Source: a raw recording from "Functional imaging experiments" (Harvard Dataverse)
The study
Two-photon imaging of one mushroom body output neuron type (MBON03, MBON04 or MBON22) in each of 27 tethered Drosophila, single- or group-housed (inferred from file labels). Each fly has five 5-minute trials; some flies were imaged with a second, freely moving fly.

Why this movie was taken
It is one recording of many, not chosen for its content. This adult female, head-fixed on an air-supported ball, was single-housed and never given a second fly (inferred from "iso-alone"). This is epoch 2 of 5 (file label "before"), about 7 min after epoch 1 began; epoch 1 is the control. One plane shows MBON04 neurites in three panels of the same field. Top, green: GCaMP6s (calcium). Middle: GCaMP6s dF/F, black (0 or less) through purple and orange to pale yellow (2.5 or more); F0 is each pixel's 20th percentile in this movie. Bottom, magenta: tdTomato, calcium-insensitive. 0.311 µm/pixel; 300 frames, 1.00 s apart, each averaging 8 raw frames; aligned on tdTomato and smoothed. No timed stimulus; walking is not shown. Focal drift, deformation and bleaching are uncorrected, so changes shared with tdTomato may not be calcium. The authors excluded the first minute because laser-scanning onset appeared to affect fluorescence.

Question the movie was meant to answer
Does calcium in the MBON04 neurites change over five minutes while the fly is alone, and if so when, where, and independently of tdTomato?

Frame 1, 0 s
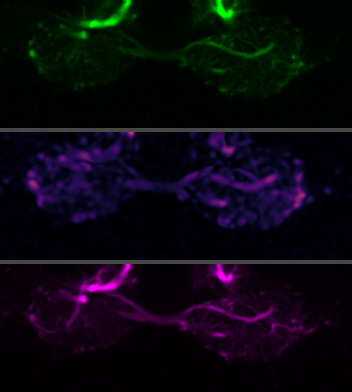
MBON04 is a glutamatergic mushroom body output neuron, with one cell per hemisphere (PMC4273437). Its dendrites branch sparsely in the β'2mp compartment, where Kenyon cell axons excite them, and it sends a dense axon to both sides of the brain (PMC4273437). PAM dopamine neurons adjust those Kenyon cell synapses, so its output carries learned or state-dependent value; activating the group of cells it belongs to causes avoidance and suppresses sleep (PMC4273436). Its axon is also an input site, because other output neurons synapse onto it (PMC7909955). Here two fine arbors, one per hemisphere, are joined by neurites crossing the midline, with a thick main neurite entering above each. The bilateral density suggests axon terminals, but a single plane cannot settle which branches are axon and which are dendrite.

GCaMP6s brightens when spikes or synaptic input raise calcium, and rises and decays over about a second or more, so this movie reports slow activity rather than single spikes. With no companion or timed stimulus, the recording probes spontaneous and internal-state-driven activity.

Both arbors begin modestly above their own low baseline, with the strongest dF/F in scattered lateral varicosities and segments of the thicker branches, and a weaker signal in the commissure. This may be mild shared activity, but scan onset, bleaching or focus could also raise these first values.

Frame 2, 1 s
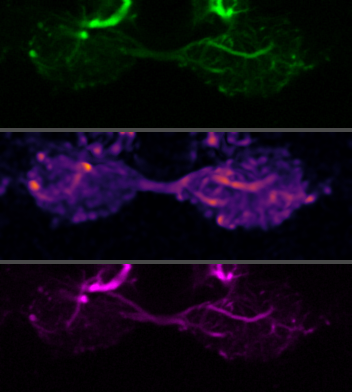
Calcium probably rises across MBON04 on both sides within this second. GCaMP gains about 20–30% on tdTomato in the fine neurites of both arbors, about 20% in the commissure and about half in the descending branch of the sparser arbor, while tdTomato in the twigs does not change. A bilateral rise this fast need not mean that both cells fired, because each MBON04 sends its axon to both hemispheres (PMC4273437); either cell, or both, could have spiked and opened voltage-gated calcium channels. One-second sampling cannot show where it began.

The rise is unlikely to be purely spontaneous. The same fly's other four recordings open with a similar jump in the first second, so laser onset probably contributes, whether by exciting the cell through light or heat or by acting on the indicator itself.

The hottest spots are less secure. The descending branch and a lateral branch of the opposite arbor now stand out in GCaMP, but twigs beside one main neurite and a lower medial branch also become clearer in tdTomato, as does the commissure slightly, so a small focus shift probably contributes there.

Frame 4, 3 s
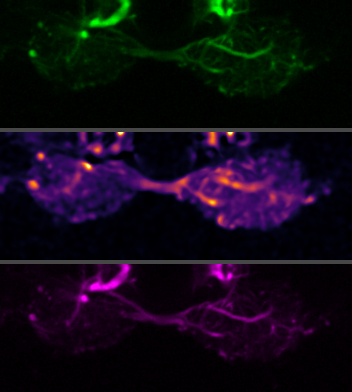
Calcium keeps building in MBON04's midline commissure and in the thicker branches, while the fine neurites of both arbors level off. From 1 to 3 s GCaMP in the commissure climbs by about 30%. Its tdTomato brightens too, by about 12%, so the crossing neurites are also coming into better focus; measured against tdTomato, the calcium rise is nearer 15–20%. The long lateral, curved medial and descending branches gain about as much.

The twigs and wide neurites therefore no longer move together. One probable reason is calibre: thin neurites have more membrane per volume, so calcium fills and clears quickly, whereas thick processes change more slowly. Continued spiking along the crossing neurites could also favour them. The steady climb does not show calcium travelling from one hemisphere to the other.

The hot spots beside the main neurites are less certain, because the dark, hot and shifting patches at their edges suggest slight movement or defocus. Scan onset also remains possible, and it too could act on thin and thick processes at different speeds.

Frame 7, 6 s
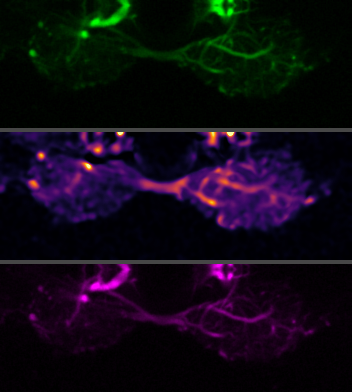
Calcium in MBON04's fine neurites is probably falling back on both sides, while the commissure stays high. GCaMP dF/F in the twigs fades gradually from 3 to 6 s, most clearly in the arbor with the sparser branches, and the long lateral branch of the other arbor also dims. The commissure gains a little more until about 5 s and then levels off, with no obvious overall change in tdTomato.

This pattern fits a brief bilateral rise that is now decaying, with pumps and exchangers clearing calcium sooner from thin processes than from thick ones. However, the long branch is also thick, so calibre alone does not explain which neurites stay high; continued spiking in the crossing neurites could contribute, as could differences in each pixel's F0.

The curved medial branch near the commissure is not good evidence of local calcium entry: it strengthens in GCaMP but also becomes clearer in tdTomato, so a small focus shift probably contributes. The slow twig decline could still include scan-onset settling or bleaching.

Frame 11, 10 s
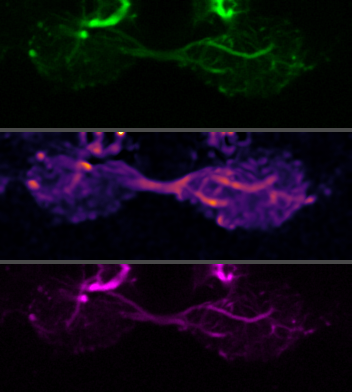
Calcium in MBON04's commissure is probably holding near its early peak while the fine neurites settle at a lower level. Commissural dF/F slips slightly from 6 to 10 s, but its tdTomato slips by about as much, so GCaMP relative to tdTomato stays level to within a few percent. The twigs fade a little until about 7 s and then change little. Thin processes have therefore lost part of the early rise and the crossing neurites have not, which fits slower calcium clearance from thick processes or continued spiking along them. The data do not separate the two.

The long lateral branch seems to recover in its outer part, but its tdTomato brightens there by a similar proportion. Nearby lateral twigs also become clearer in tdTomato, so its earlier dimming and present recovery mostly reflect focus rather than calcium. The main neurite above the same arbor is clearly affected by movement, since its hot spots weaken at 8 s, return at 9 s and weaken again at 10 s as its tdTomato outline changes in step.

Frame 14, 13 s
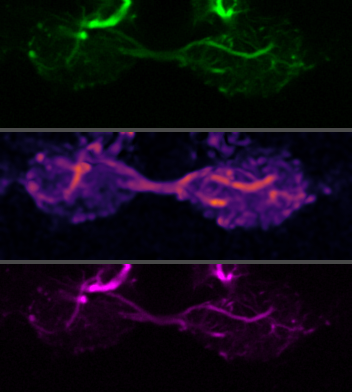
MBON04 has a second, smaller calcium rise on both sides, beginning at 11 s. In that second GCaMP relative to tdTomato jumps by about 12% in the fine neurites of the sparser arbor, 5% in those of the opposite arbor and about 17% in the descending branch; twig tdTomato gains only a few percent. By 13 s the twigs are already easing, while the commissure has climbed about 5% more slowly. A brief burst of spiking or synaptic drive reaching both arbors would fit, with thin neurites filling first and the crossing neurites lagging.

The commissure's dF/F nevertheless dips by 13 s, because its tdTomato falls by about a tenth as the brain shifts slightly. The same shift sharpens the descending branch and the outer long lateral branch in tdTomato, so part of their brightening is focus and part is calcium.

Focus is clearly involved elsewhere: the connecting part of the curved medial branch fades in both reporters while its tip stays bright, and a rim neurite of the opposite arbor sharpens in both. Such opposite changes within one plane look more like tilt or deformation than signalling between branches.

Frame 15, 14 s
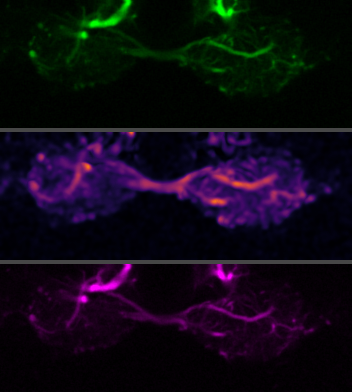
MBON04's second calcium rise is already fading in the arbors. Within this second GCaMP relative to tdTomato drops by about 4% in the fine neurites of both sides and about 6% in the descending branch, while the commissure hardly changes. Weaker drive with quick clearance from thin processes fits this, and the crossing neurites again lag behind. The rise in the twigs therefore lasted only about three seconds.

The commissure looks brighter in dF/F, but its tdTomato brightens by about a tenth, so that gain is focus. The descending branch loses dF/F along most of its length and also loses some tdTomato, so its fall mixes calcium clearance with a small focus change, whereas the long lateral branch of the other arbor stays high. The hot spot where the descending branch meets the main neurite persists at a bright, movement-prone edge, so it is poor evidence of separate calcium entry there.

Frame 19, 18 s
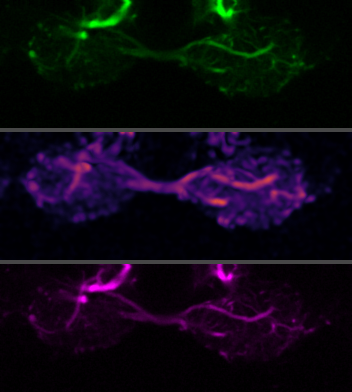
Calcium in MBON04's commissure is probably now falling, the last part of the cell to do so, while staying above its starting level. Commissural dF/F changes little to 15 s, then slips through 18 s. About half of that loss is shared with tdTomato and so reflects focus, but GCaMP relative to tdTomato still falls by about 8%. The fine neurites of both arbors flicker but end close to where they began. This supports a late, slow recovery in the crossing neurites, through continued clearance or reduced spiking, although bleaching specific to GCaMP could contribute.

The last second also carries a small focus change or deformation. Beside one main neurite, the hot spot dims and spreads and a short side neurite emerges in GCaMP, while a loop and the rim neurite of that arbor become clearer in tdTomato. In the opposite arbor, the medial branch leaving the commissure strengthens as the middle of the long lateral branch weakens. These mixed, simultaneous changes are weak evidence for separate calcium signals in individual branches.

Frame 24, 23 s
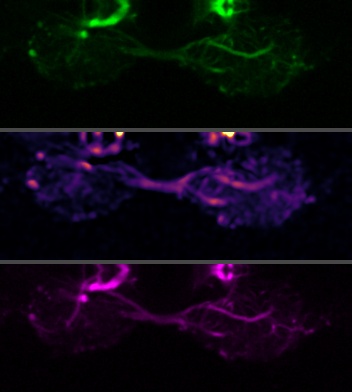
Calcium in MBON04 probably falls in the arbors and the commissure together. GCaMP relative to tdTomato drops by about 7–10% in the fine neurites and in the commissure, and by about 20% in the descending branch, mainly between 18 and 21 s, then nearly levels off in the sparser arbor. Reduced drive followed by calcium clearance could explain these losses, though recovery from scan onset would look the same. The descending branch almost disappears in dF/F but remains visible, if somewhat fainter, in tdTomato, so its loss is mostly calcium.

The commissure seems to stay raised in dF/F only because it moves into better focus: its tdTomato gains about a tenth as its calcium declines. It gives no sign of continued spiking in the crossing neurites alone.

The focus shift shows elsewhere too. Both main neurites change outline in tdTomato as very hot patches appear along them, and the rim neurite fades in both reporters. Those patches, and the varicosities that brighten near the rim, are therefore weak evidence for local calcium entry.

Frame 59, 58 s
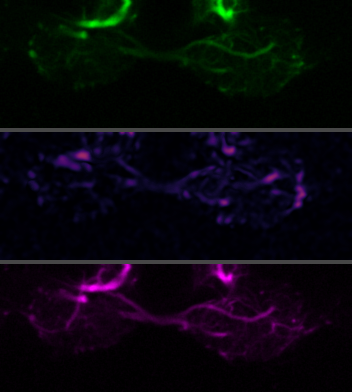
MBON04's calcium declines smoothly towards a low baseline in both hemispheres, with no new bilateral rise. GCaMP relative to tdTomato in the fine neurites and the commissure falls by about 15–20% between 23 and 58 s, most of it by 45 s, when tdTomato outlines nearly match those at 23 s. Reduced synaptic drive and calcium extrusion would explain this, but the same fly's other recordings begin with a similar decline, so settling after scan onset and GCaMP bleaching probably contribute.

From about 30 s the brain begins to alternate between two positions in the imaging plane. In one, the lateral rim varicosities and outer long branch are sharp and hot; in the other, the commissure and medial branches are. It sits in the rim position at about 30–34, 39–44 and 52–58 s, and is leaving it as this stretch ends. Commissural tdTomato swings with dF/F, falling by up to about 40% as the rim comes into focus, and one main neurite changes from a ring to a hook in both reporters. The hot spots at the rim and the disappearing commissure therefore show which neurites lie in the plane, not local calcium entry or silence.

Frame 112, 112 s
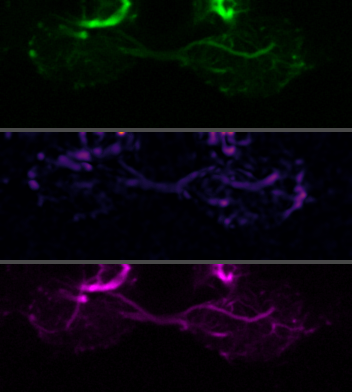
MBON04's calcium stays near its low baseline in both hemispheres. GCaMP relative to tdTomato in the fine neurites varies by only a few percent from 59 to 112 s, with no bilateral rise comparable to those in the first 15 s. Low synaptic drive fits this quiet stretch.

The main event is mechanical: the brain flips between the rim and commissure positions about every five to seven seconds, completing a cycle in roughly 10–14 s. At 99 and 107 s it lies beyond the usual commissure position, so looping neurites replace the long branch in both reporters and the commissure looks hot; at 102 and 104 s the commissure nearly vanishes as the lateral rim strengthens. Commissural tdTomato rises and falls in step with dF/F, so these swings are movement rather than activity. Their regularity suggests a visceral or muscular pump. Reversals in heartbeat direction, seen in many insects including flies (PMC2944847), are one candidate and rhythmic proboscis or gut contractions another, but none is shown. Twig calcium does not visibly follow the swings, so the movement is not obviously driven by or driving MBON04.

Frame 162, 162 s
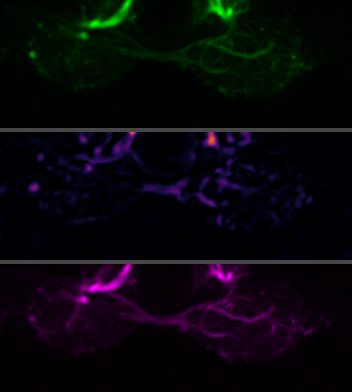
MBON04 remains near its low calcium baseline in both hemispheres, with no sustained bilateral rise. GCaMP relative to tdTomato in the fine neurites stays within several percent throughout, and at 149 s, when tdTomato outlines lie much as they did at 112 s, the twigs and commissure are similarly faint. Low synaptic drive fits this, though GCaMP bleaching could contribute to slightly lower values in the lateral branches.

The brain keeps alternating between its two positions. From 150 to 155 s it sits in the rim position: the lateral rim is hot and the commissure disappears in dF/F, with commissural tdTomato reduced by about a third. A brief jerk doubles the main neurite's outline in both reporters at about 152 s. At 156–157 s the brain flips past the commissure position, so the rim dims, the commissure returns, and a second neurite arches across the midline between the main neurites, brightening in tdTomato too. The arch nearly fades by 162 s as the long branch returns. The overshoot and settling look like tissue carried by a repeating movement, and the arch's dF/F reflects a neurite normally out of the plane, not a calcium wave crossing between hemispheres.

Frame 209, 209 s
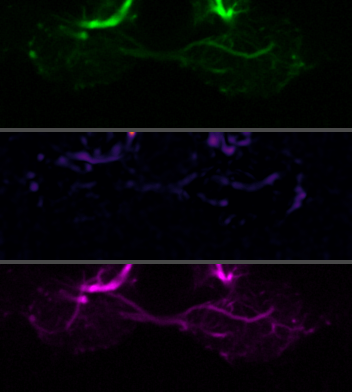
MBON04 remains near its low calcium baseline in both hemispheres. GCaMP relative to tdTomato in the fine neurites stays within several percent from 163 to 209 s, with no sustained bilateral rise, and at 198 s, when tdTomato outlines nearly match those at 162 s, dF/F in the commissure and medial branches is about the same. Persistently low synaptic drive fits this.

The brain's two-position cycle continues, with flips every four to nine seconds, so the same views recur: it lies near the commissure position at both 196 and 206 s, with similar dF/F each time. The excursions past that position grow. Arch tdTomato rises at 170, 179, 185 and 193–196 s and most strongly at 207 s, when the main neurites splay, the arbors blur in both reporters and the arch across the midline becomes very hot. By 209 s the arch is gone and the long lateral branch is back. The repeated appearance of the arch in both reporters supports a separate crossing neurite at another depth, not a calcium wave. Such brief, repeated overshoots fit muscle contractions or pressure pulses, perhaps from the proboscis, gut or heart, though none is shown.

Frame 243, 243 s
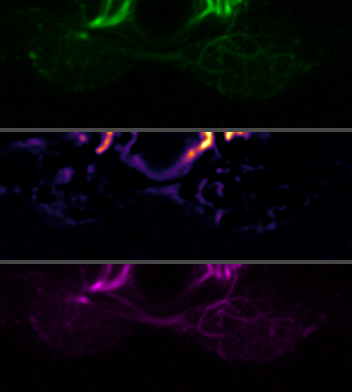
MBON04 stays near its low calcium baseline in both hemispheres through 243 s, with GCaMP relative to tdTomato in the fine neurites as low as at any time so far. At 235 s, when tdTomato outlines are fairly close to those at 209 s, the commissure is slightly stronger and the long lateral branch weaker, but tdTomato shifts the same way, so this is a small depth difference rather than a change in synaptic drive.

The brain's two-position cycle continues, with a flip about every six or seven seconds: the rim position from about 210 s, the commissure from 217, the rim from 223, the commissure from 230 and the rim from 236. From 230 to 233 s the commissure, curved medial branch and faint arch stay raised; by 238 s they have given way to the lateral rim and main-neurite hot spots, which persist to 241 s. At 242–243 s the brain flips again and overshoots, so the main neurites splay in both reporters and the arch is hot. The holds between abrupt flips suggest a sustained contraction or pressure that switches on and off, perhaps in the proboscis, gut or heart, but none is shown.

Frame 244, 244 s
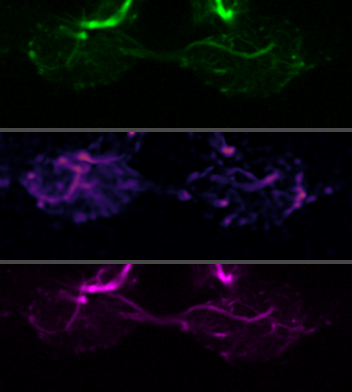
MBON04 begins its first broad calcium rise since the early decline, and it appears on both sides within this second. In the arbor with the descending branch, GCaMP dF/F goes from near zero to a diffuse glow through fine neurites and the descending branch. Compared with quiet moments at similar tdTomato outlines, GCaMP there is already about 45% higher in the twigs and about 65% higher in the descending branch. The opposite twigs are about 25% higher, less obvious by eye because their dF/F is patchy, and the commissure about 10%. Spikes or synaptic input onto these neurites, perhaps linked to a change in behaviour, could admit calcium this quickly.

The brain moves back from its excursion in the same second: the arch disappears, the main neurites become compact and the opposite long lateral branch returns in both reporters. That accounts for the brightening of the long branch and rim varicosities, and for much of the commissure's darkness in dF/F, since its tdTomato is low at this position. The rise is therefore stronger or earlier on one side rather than one-sided, and whether one or both MBON04 cells fired remains open.

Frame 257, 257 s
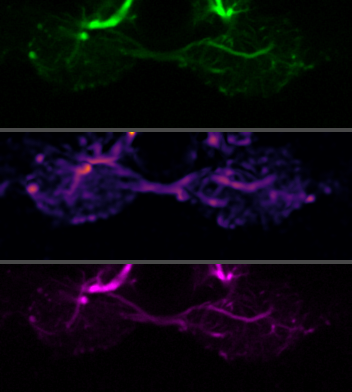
MBON04's calcium rise becomes strong in both hemispheres, eases only partly, and then rises again. At its height GCaMP is about 50% above quiet moments with similar tdTomato outlines: at 245 s in the sparser arbor, which peaks again at 249–250 s, and at 247 s in the opposite arbor. By 255 s the opposite twigs have lost about two-thirds of this and look almost dark in dF/F, but the sparser arbor keeps more than half of its rise, so it has not returned to baseline. By 257 s the twigs on both sides and the descending branch glow again, while tdTomato shows no comparable gain. This fits repeated bouts of spiking or shared synaptic drive, with calcium only partly cleared between them.

The commissure follows more slowly, climbing until about 250 s and then declining little as the twigs fade. The same lag appears after allowing for position, so slower exchange in thick processes, or residual spiking, is credible.

Depth change still contributes: at 253–255 s the main neurites splay slightly and a connecting neurite sharpens in both reporters, then partly reverses, which exaggerates the apparent loss of twig signal. The twigs at 257 s are brighter than at 251 s despite similar tdTomato outlines, so focus alone cannot explain the second rise.

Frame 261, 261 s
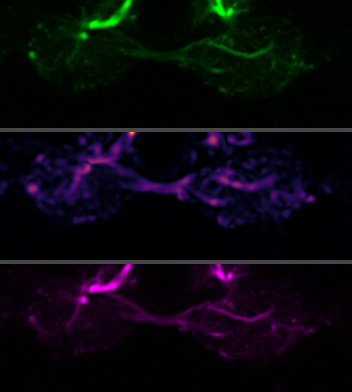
MBON04's second bout in this late stretch is decaying in both hemispheres. In the sparser arbor GCaMP relative to tdTomato peaks at 257 s and has lost about half of its rise by 260–261 s, although slightly brighter tdTomato holds dF/F up through 258 s. The opposite twigs peak a second later and lose less. Reduced drive, with pumps and exchangers clearing calcium from thin processes, fits a decline over about three seconds.

This decay is cleaner than the one at 248–255 s. The main neurites and larger branches keep nearly the same tdTomato outlines at both ends, despite a slight shift at 258–259 s, so a large depth change is unlikely. It strengthens the case for real calcium transients in the twigs.

The commissure and the middle of the long lateral branch follow with a short delay: relative to tdTomato they rise until about 258 s and then ease. In dF/F the commissure looks steady because its tdTomato gains a few percent. The descending branch weakens modestly. Slower clearance or residual spiking could sustain these thicker processes.

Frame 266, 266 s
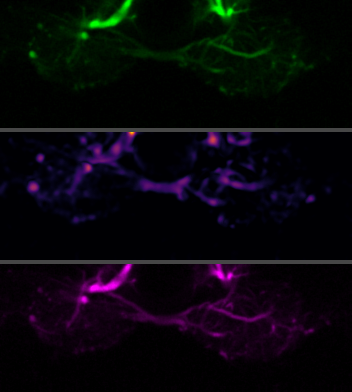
MBON04's calcium falls further on both sides but has probably not reached its quiet baseline. The fine neurites of both arbors drop to near zero in GCaMP dF/F by 266 s. Compared with quiet moments at similar tdTomato outlines, however, GCaMP is still about 20% higher in the twigs of the sparser arbor and in the commissure, about 10% higher in the opposite twigs, and about 45% higher in the descending branch. Weaker drive, with calcium continuing to be cleared, would explain a decline that is incomplete. The long lateral branch now loses dF/F too, mainly in its outer part, as does the neurite linking the sparser arbor to the commissure. Part of that loss is shared with tdTomato; the rest fits thick processes recovering along with the twigs.

The brain shifts briefly at 264–265 s: the main-neurite outlines change, the commissure dims and the outer long branch and lateral rim strengthen, then all largely reverse by 266 s. The commissure's dF/F returns to its 261 s level because its tdTomato has brightened, while GCaMP relative to tdTomato has declined, so it is not evidence of continued spiking.

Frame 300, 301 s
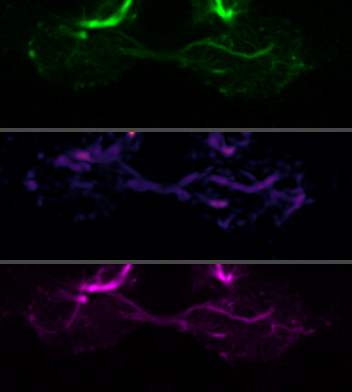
MBON04 has another broad calcium rise on both sides. After a weak, fluctuating glow from about 273 s, twig calcium climbs at 279–281 s and stays raised to about 287 s, roughly 40–45% above quiet moments at similar tdTomato outlines. The descending branch peaks at about 286 s. By 290–292 s the twigs on both sides have lost about half of this, then rise slightly again at 295–299 s, and at 301 s they remain about 20% above the quiet level. Twig tdTomato does not change comparably. Renewed bouts of spiking or shared synaptic drive, followed by calcium clearance, would fit. The commissure rises more gently and falls about two seconds after the twigs, as expected for slower clearance in thick processes.

The brain also changes position. At 281 s it steps towards the lateral rim, brightening the rim and outer long branch in both reporters, and at 297–299 s it does so again: the commissure vanishes in dF/F as its tdTomato falls by about a third, and the lateral rim and main-neurite spots become hot. This largely reverses by 301 s. Commissural dF/F alone is therefore poor evidence about spiking, and movement-linked drive cannot be excluded as a cause of the rises.

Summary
MBON04 samples Kenyon cells through sparse β'2mp dendrites and sends dense axons to both hemispheres (PMC4273437), so either cell can brighten both arbors. GCaMP6s follows its calcium over seconds. GCaMP rose in both arbors at 1–3 s and again, briefly, at 11–13 s, then declined in twigs and commissure to a low baseline by about 50–58 s. The first rise opens all five of this fly's recordings, so scan onset probably causes much of it.

From about 30 to 243 s the brain alternated abruptly between two positions in the imaging plane, with a cycle of roughly 12–13 s. Twig GCaMP relative to tdTomato stayed nearly flat throughout.

At 244 s the large swings stopped and calcium rose in both arbors, first and more strongly in the one with the descending branch. It peaked at 245–250 s, eased partly by 255 s, rose again at 257–258 s and declined by 266 s without fully recovering. Another rise lasted from about 279 to 287 s, with a weak one at 295–299 s.

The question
Yes. MBON04 calcium changes while the fly is alone: after a quiet period of about three minutes, twigs on both sides rise by about 40–50% relative to tdTomato at similar brain positions. The twigs respond first; the commissure rises less and a few seconds later. The 1–13 s changes are as large but fall within the authors' excluded minute.

These late rises are independent of tdTomato in the twigs, the descending branch and, once its tdTomato is allowed for, the commissure. Raw dF/F in the commissure, arch, lateral rim and main-neurite hot spots mostly tracks position. Neither spike rate nor cause can be read out.

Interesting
1. The brain's movement has a slow, two-position rhythm, seen less regularly in this fly's other epochs. Periodic heartbeat reversal, known in flies (cited in PMC2944847), could alternate pressure in the head; gut or proboscis contractions could also do it. I am confident in the rhythm, but not in its cause. Filming the heart, proboscis and abdomen during volumetric imaging would test this.

2. Twig calcium is higher when the large swings are absent. The two are also inversely related in the other four epochs, strongly in the first and third and weakly in the fourth. A change of behavioural state could alter both, for example from rest to walking. Confidence is moderate for the association, since one fly supplies few transitions, and low for the cause. Walking records with depth-matched analysis would test it.

3. The descending branch shows larger GCaMP changes than the twigs, about 80% above quiet at 245–250 s, and it stays raised longer after 258 s. Local input could explain this: other output neurons synapse onto MBON04's axon, some of them on restricted parts of it (PMC7909955). Confidence is low to moderate because this branch also shifts with focus. Fast volumetric imaging while driving Kenyon cells or those output neurons could separate local entry from spiking.

